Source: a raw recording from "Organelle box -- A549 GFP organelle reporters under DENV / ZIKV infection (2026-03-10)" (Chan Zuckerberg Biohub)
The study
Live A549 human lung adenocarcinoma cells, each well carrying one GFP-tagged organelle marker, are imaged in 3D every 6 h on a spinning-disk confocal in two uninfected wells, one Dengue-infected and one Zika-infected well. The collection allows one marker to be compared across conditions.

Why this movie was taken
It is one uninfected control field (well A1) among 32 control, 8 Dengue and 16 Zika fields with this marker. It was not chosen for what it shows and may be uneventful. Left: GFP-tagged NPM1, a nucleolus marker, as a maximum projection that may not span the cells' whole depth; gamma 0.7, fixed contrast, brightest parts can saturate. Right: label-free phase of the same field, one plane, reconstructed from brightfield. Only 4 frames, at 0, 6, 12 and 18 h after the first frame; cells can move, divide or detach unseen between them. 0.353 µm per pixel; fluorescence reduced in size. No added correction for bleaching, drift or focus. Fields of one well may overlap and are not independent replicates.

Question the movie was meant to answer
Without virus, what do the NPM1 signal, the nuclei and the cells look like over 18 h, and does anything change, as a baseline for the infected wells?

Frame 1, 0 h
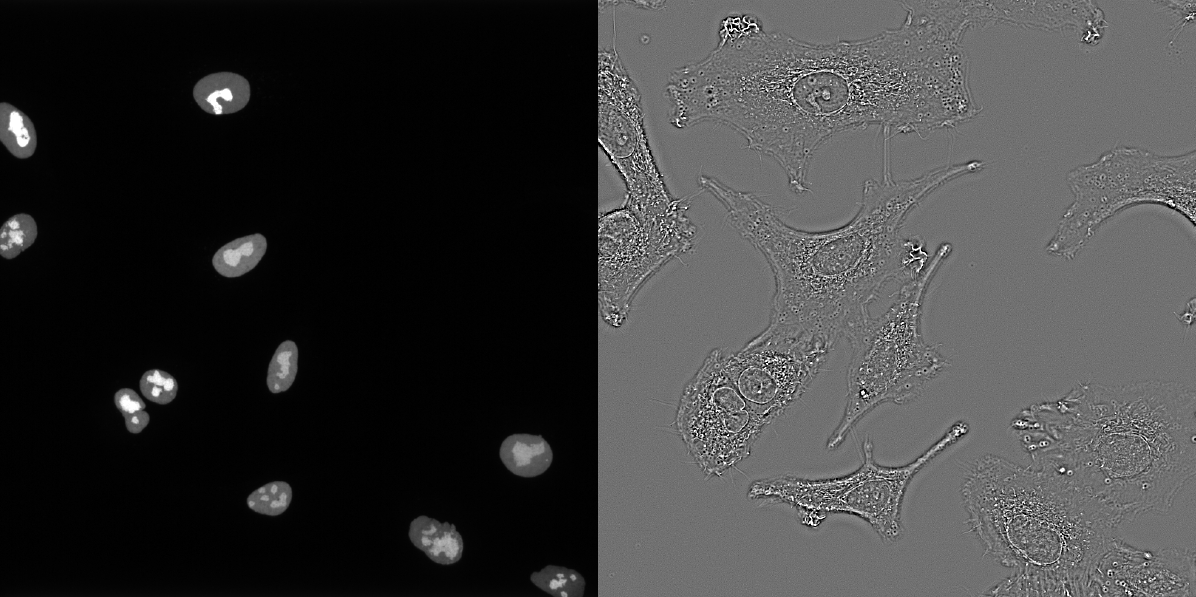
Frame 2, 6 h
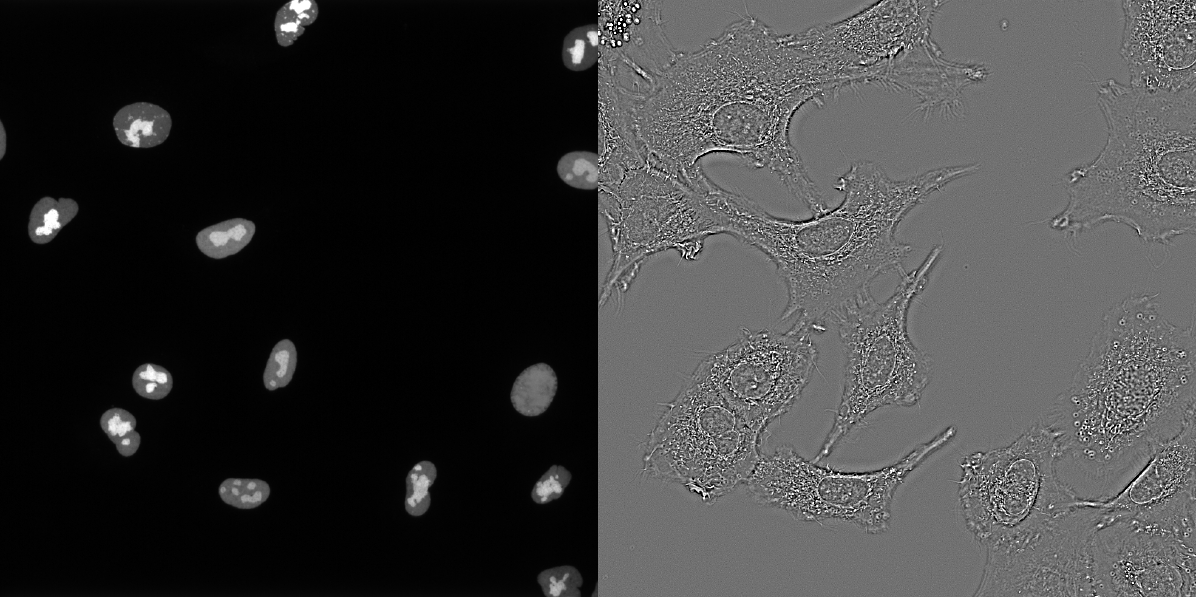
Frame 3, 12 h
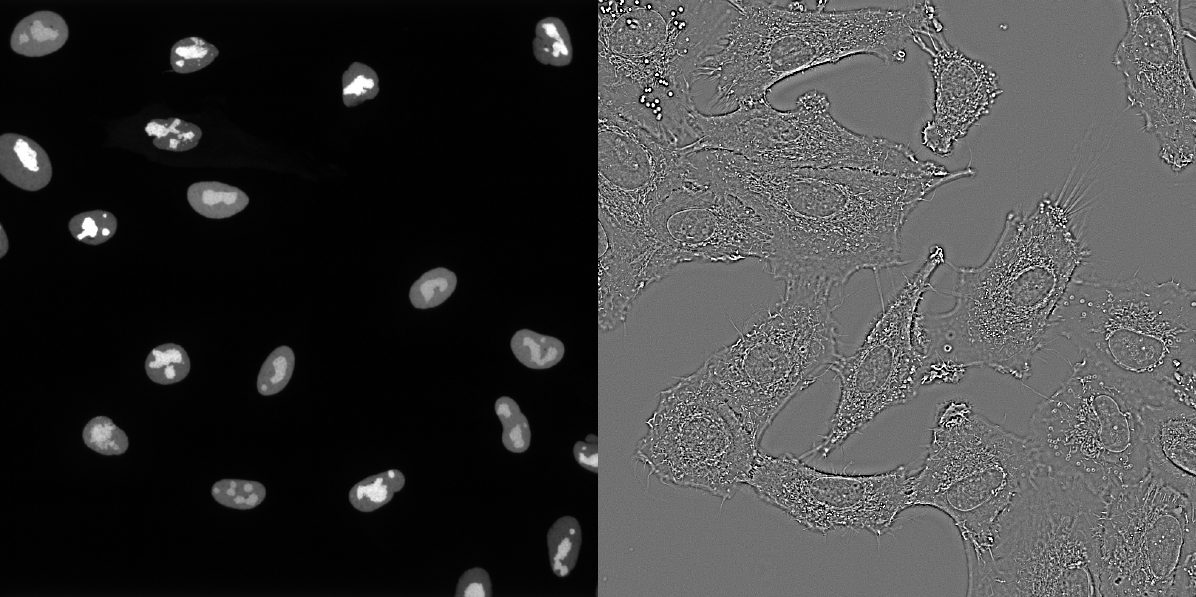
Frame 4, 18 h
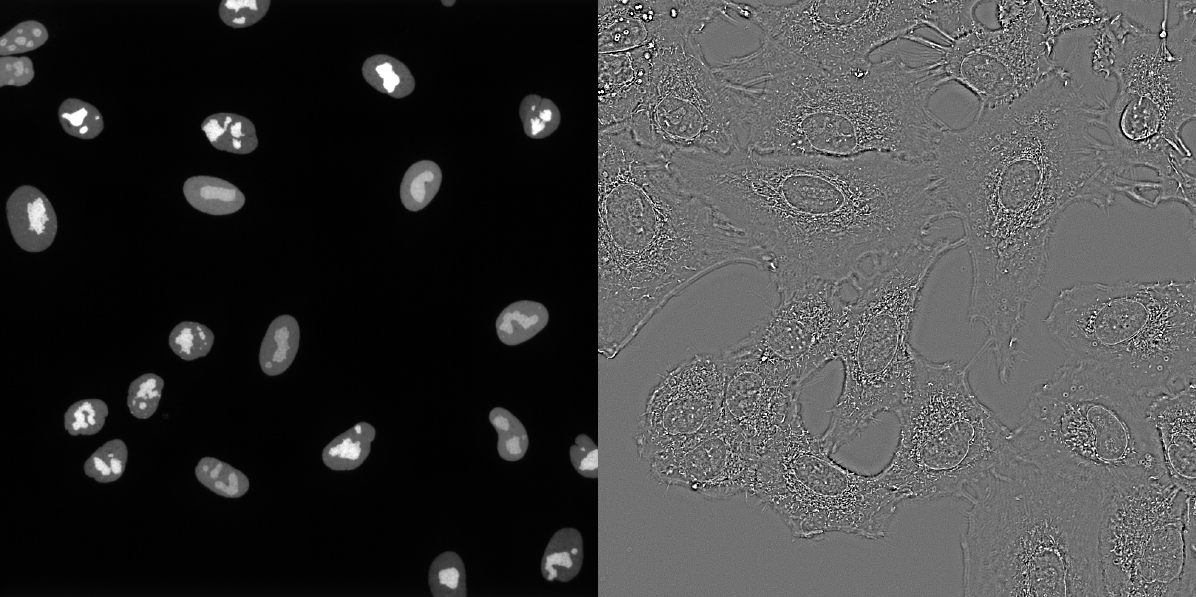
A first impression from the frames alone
Two persistent, possibly heritable NPM1 partition states in one uninfected population. Seen: some nuclei hold dim, smooth-bodied nucleoli over a relatively high nucleoplasmic NPM1 pool. Others hold saturated, lobed nucleoli over a similar or lower pool. The two-lobed and satellite-bearing nuclei stay low-contrast for 18 h. The probable daughters of the dispersed-NPM1 cell, and of the granule-filled corner cell, are low-contrast like their presumed mothers. Known: in multicomponent nucleoli the nucleoplasmic NPM1 level is not fixed, and raising total NPM1 can lower its partition ratio. Expression level alone would not easily explain nucleoli that are dimmer while the nucleoplasm is not. Inference: nucleolar composition or rRNA output may be a cell state that survives mitosis. Thinner nucleoli in flatter cells, gamma 0.7 and saturation are rival explanations.

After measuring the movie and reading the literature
Two lasting NPM1 patterns among neighbouring uninfected cells
Most nuclei in this uninfected field fall into two groups, one packing tagged NPM1 tightly into the nucleolus and one leaving more of it in the rest of the nucleus; followed cells stayed in their group for up to 18 h, and in three likely divisions the probable daughters matched the mother, most simply because the reporter line may be a mixture of clones, which was not tested.

What could not be tested comes first: genotype, untagged NPM1, rRNA synthesis and depth-corrected nucleolar brightness. The cause is therefore inferred.

NPM1 gathers in the nucleolus, with a thinner pool in the nucleoplasm. The first reader saw cells that hold it poorly, and the pixels agree. With display gamma undone, 22 of 52 nucleus counts have a nucleolus-to-nucleoplasm ratio near 2, 27 of 52 lie above 3.25 and 3 lie between. The low counts come from about six lineages. Low nuclei have a dimmer nucleolus (0.60x), brighter nucleoplasm (1.26x) and slightly less mean GFP (0.83x): mainly redistribution. The split survives removing saturated nuclei, matching brightness and a half-bright frame. A projection artefact is unlikely but not formally excluded. Two groups are a simplification: in this movie three fit better, and one nucleus elsewhere stays near 2.8. 'Smooth versus lobed' fails.

The groups last. Three low nuclei stay at 1.9-2.2 for 18 h, and 0 of 23 links here change group. Across six movies 5 of 159 seem to, against 36 by chance; none convinces on viewing, though one cannot be ruled out.

Inheritance is likely, not shown, because divisions pass unseen between frames. In three likely low-mother divisions all six probable daughters are low, one cut by the edge and one with another possible mother. Close, similar-sized pairs match more than random cells (32 of 32 against 25.4 expected), but none of these pairs is low-low, so the test speaks mainly for high cells.

Low cells also occur in a second control well and in a Zika and a Dengue field, 3 of 5 other movies, and are absent among settled cells of the other two. They cluster in three fields but not here. Infection is not needed.

The first reader proposed inherited composition or rRNA output. Nothing here measures either. In controls nucleoli look as distinct in phase in both groups, which hints that the tagged protein, not the nucleolus, differs; in infected fields the measure leans the other way. The nearest paper opened, PMC11037917, finds mixed genotypes with mutated tags and indels in tagged cells, and PMC5383266 shows that tagged NPM localises by its sequence and its untagged partners. A mosaic reporter line is my leading explanation, about 55%; an inherited nucleolar state stays possible, about 15%. What is left as new is the two-group partition followed over time in this reporter.

Practically, averages of NPM1 partition may depend on how many low-type cells a field contains. Genotyping and staining sorted low and high cells would decide the cause.

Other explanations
1. Inherited nucleolar state (composition or rRNA output), about 15%. For: persistence, likely inheritance, redistribution at similar GFP; slightly smaller nucleolar share (0.24 v 0.25) and the phase lean in infected fields. Against: similar phase contrast in controls. rRNA not measured.

2. More total (tagged plus untagged) NPM1 lowering partition, about 12%. For: brighter nucleoplasm. Against: lower mean GFP, dimmer nucleolus, split at matched brightness. Untagged NPM1 unseen, so not excluded.

3. Natural A549 subclones differing in chromosomes or NPM1 modifiers, about 10%. Same predictions as the mosaic line; not separable here.

4. Cell-cycle phase or stress, about 5%. For: just-divided nuclei, probably from high cells, read 2.1 and 2.4 in uninfected1_3. Against: settled low nuclei persist 18 h; many other new pairs read 4.7-7.

5. Projection, thickness, focus, gamma or saturation, about 3%. Raw 3D stacks were not available, so thickness correction could not be done. Against: a maximum projection does not sum depth, low nucleoplasm is brighter, areas match, and the split survives gamma reversal, unsaturated nuclei and a half-bright frame.

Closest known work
Nearest opened: PMC11037917 (passages), split-mNeonGreen tagging in iPSCs. Same: tagged cells carry diverse genotypes (mutated tags, indels; homozygous brighter). Differs: iPSCs, no NPM1 passage returned, no nucleolar partition classes. Left as new: a two-group NPM1 partition followed in time in an A549 reporter.

PMC5383266 (passages opened): fluorescent NPM with C-terminal mutations; localisation depends on sequence and untagged NPM. Differs: transient transfection, cytoplasm versus nucleolus, no lineage.

PMC5827731 (passages opened): truncated NPM1 partitions several-fold differently into droplets. Differs: mostly in vitro.

PMC13663732 (passages opened): tyrosine-phosphorylated NPM1 is mainly nucleoplasmic. Differs: stress response.

PMC5133708 (abstract only): oxidation-driven release. Differs: transient.

The idea that raising NPM1 lowers its partition ratio was searched for and no such paper was retrieved; it stays an untested lead.

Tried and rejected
- Gamma, saturation, exposure and flatness as the whole cause: unlikely; 3D thickness correction not possible here.
- Brightness alone or with area, nucleolar share and outline: cross-validated AUC only 0.70-0.71.
- Smooth versus lobed as a group trait: no difference.
- Infection as cause: low cells in both control wells.
- Strict two-class claim: weakened by the three-group fit in main and a steady 2.8 nucleus.
- My first choice of daughters of the dispersed cell: replaced after distances and phase were checked.
- Just-divided nuclei with GFP still in the cytoplasm: not used as inheritance evidence.
- Five apparent switches: none convincing, one not excluded.
- Clustering in main: not significant.
- One close pair was mixed (4.8 and 1.9, uninfected2_3).
- A search on A549 subclones was refused, limit reached.

